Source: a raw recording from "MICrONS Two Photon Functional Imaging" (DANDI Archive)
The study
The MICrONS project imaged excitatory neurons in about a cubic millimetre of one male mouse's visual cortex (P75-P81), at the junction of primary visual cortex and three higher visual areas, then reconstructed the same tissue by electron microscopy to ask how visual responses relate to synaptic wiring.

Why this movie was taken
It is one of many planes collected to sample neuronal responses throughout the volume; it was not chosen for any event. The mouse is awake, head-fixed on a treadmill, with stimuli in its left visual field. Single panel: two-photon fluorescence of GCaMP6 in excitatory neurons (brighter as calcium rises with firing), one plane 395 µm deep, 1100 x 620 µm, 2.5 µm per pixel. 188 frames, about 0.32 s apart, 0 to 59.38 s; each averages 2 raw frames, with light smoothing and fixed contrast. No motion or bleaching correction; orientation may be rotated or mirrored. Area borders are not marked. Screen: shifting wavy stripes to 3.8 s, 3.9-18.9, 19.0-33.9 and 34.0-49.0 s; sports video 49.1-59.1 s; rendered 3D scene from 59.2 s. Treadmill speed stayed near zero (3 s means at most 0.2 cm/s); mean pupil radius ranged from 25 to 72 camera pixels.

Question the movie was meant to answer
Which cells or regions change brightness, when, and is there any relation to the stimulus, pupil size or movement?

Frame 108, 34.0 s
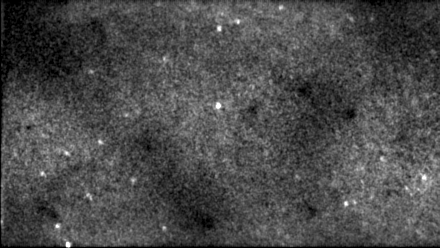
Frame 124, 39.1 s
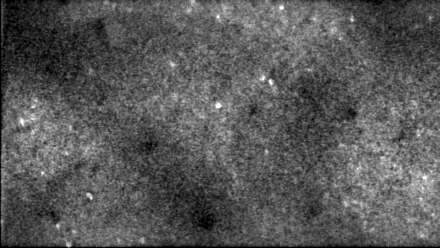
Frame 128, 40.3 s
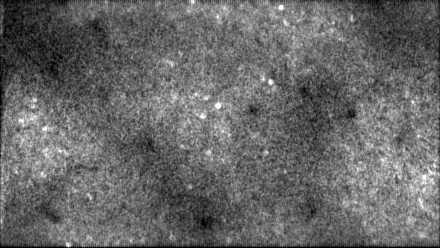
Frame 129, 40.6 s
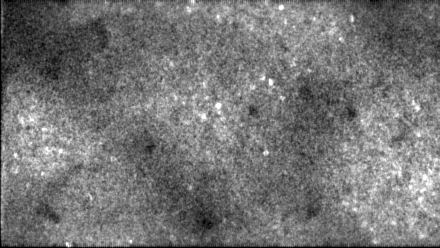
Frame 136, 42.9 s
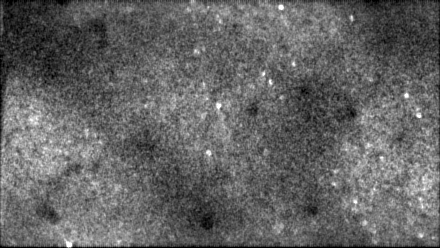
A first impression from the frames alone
A set of long-lasting bright cells disappears around the video's start as previously unseen cells take over. Seen: besides the mid-field neuron already described, a lower-edge cell and an upper-border cell stay bright through most sampled frames from about 32 to 50.8 s, then fade or vanish by about 52.4 s. An upper-right cell visible repeatedly before 50 s also does not stand out afterwards. In the other direction, the right-hand main cell and the one above it are not distinct in earlier sheets but last for seconds in the video. Inference: this could be a class switch between cells driven by stripes and cells driven by natural video. Against it, persistently bright cells may simply be rich in indicator, and losing several together while plane texture changes is what a focus shift would do. The plane is not wholly replaced: at least two neurons seen at 25-34 s reappear at 54-59 s. Because these returning cells coincide with dilation, they are useful but imperfect controls.

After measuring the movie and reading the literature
Different neurons light up when stripes become video
At the one moment when wavy stripes gave way to a sports video, 35 of 42 brightly active spots faded within about three seconds while 14 others appeared, most likely because different visual neurons respond to different pictures, although a single switch cannot prove that.

One switch cannot show that cells prefer a class of picture, and there is no stack to settle depth. Within those limits the handover is real. At 49.1 s, as stripes give way to a sports clip, 3 of 4 named cells (mid-field, upper-border, upper-right) lose most of their contrast; the lower-edge cell only halves. The right main cell, silent through the stripes, turns on within a frame or two and the cell above it climbs over two seconds. In an automatic sample 35 of 42 bright spots fell below 40%, the largest fraction in the movie, and pattern correlation across the switch was at its lowest. Fourteen spots came on, which is unexceptional (13 at another time). Turnover never stops: near 25 s, with no screen change and a dilating pupil, 24 of 37 bright spots faded.

Is it focus? Probably not mainly. Mid, upper-border and upper-right cells decline from different times with constants of 1.4-2 s, as calcium clearing would give. Comparing minimum with minimum, 28-29 of 35 fading spots had been as dim at some point in the stripes; for the other 6-7 this argument fails. Three of four named cells had dimmed before, so constant indicator brightness does not explain them. Upper right had not, but it and the mid cell brighten in the final frame, just after the next scene starts. That is one frame, and by a matched test only 1 of 35 fading spots does so, so I give it little weight. Vessels and lateral position hold.

Against me, background texture matches the video less well than stripe clips match each other (0.71-0.72 against 0.76-0.81), and brightness does not account for it. The change is gradual, about 4 s, like calcium decay, and similar partial swings recover during stripes, but a slow small axial drift would also be gradual. A comparable drop occurs with noise-to-3D in rec_15988233; whether texture reverses with stimulus is inconsistent across movies. The pupil is small and nearly flat at the switch, so arousal does not time it.

Elsewhere, 2 of 13 class switches gave exceptional turnover, and 1 of 2 parametric-to-natural ones. So I claim only that cells in this plane changed with this change of picture; tuning to this clip's content is an equal or simpler cause. The source passages I read do not report it. Separate populations for gratings and natural movies are established in mouse V1: 48% movie only, 9% gratings only, 20% both; stimulus category is decodable in most visual areas. What remains is one clear example of a known kind. The repeated Trippy seeds and clips in this scan would separate class from clip.

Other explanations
Axial shift as main cause (about 8%): texture change for; staggered decay, earlier equal dimming in most fading spots and stable vessels against. A small additional drift is not excluded.
Constant brightness from rich indicator: rejected for 3 of 4 named cells, which dimmed during stripes; not excluded that way for upper right, but it still fell to 0.02.
Arousal: pupil small and nearly flat at the switch (31, 28, 34), and similar small pupil at 15-21 s lacked this turnover; 3 s pupil against mean brightness r = -0.57. May contribute to darkening after about 52 s, to the returning cells and to turnover near 25 s (about 30% as contributor).
Ordinary turnover coinciding by chance (about 7%): the switch is the extreme, but n = 1, 24 of 37 spots fell near 25 s without a switch and new-on counts are not exceptional.
Bleaching: against sudden gains, recoveries and non-monotonic brightness.
Clip-specific versus class-specific drive: untested; clip or feature tuning is at least as likely.
Processing: averaging 2 raw frames, smoothing and fixed contrast cannot create opposite changes in neighbouring cells; fixed contrast clips peaks and dark regions, and the 60 s excerpt is what limits the test to one switch.

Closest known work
Nearest: PMC8397766 (opened in passages): mouse V1 two-photon; 47.7% of neurons responsive to natural movie only, 9.1% gratings only, 20.4% both; response strengths uncorrelated (r = 0.01). Same: largely separate responsive sets for artificial and natural video. Differs: V1, repeated trials, gratings not Trippy, no transition moment. Nothing substantive is left as new beyond one example of the transition.
PMC6071196 (opened in passages): stimulus category decoded near-perfectly from 128 neurons in all visual areas except VISrl; a decoder, not single-cell handover.
PMC10951403 (not opened, abstract): texture selectivity in V1 and LM. PMC11981942, PMC11981947 (not opened): related MICrONS papers.

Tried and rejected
Registration failed once, redone. Earlier '33 of 35 already as dim' compared a minimum with a mean; replaced by minimum-to-minimum, 28-29 of 35. Earlier 'three fading spots return in the last frame' used an unmatched baseline; matched, 1 of 35. Reversal of background texture with stimulus as evidence against focus: withdrawn. Sports texture was 0.86 across an intervening 3D clip at 0.82-0.83 in rec_15988238, but its 3D clips did not return (0.79), nor did texture in rec_15988235 or rec_15988227. Exclusive-cell counts per block inflated by overlap and end effects, unused.

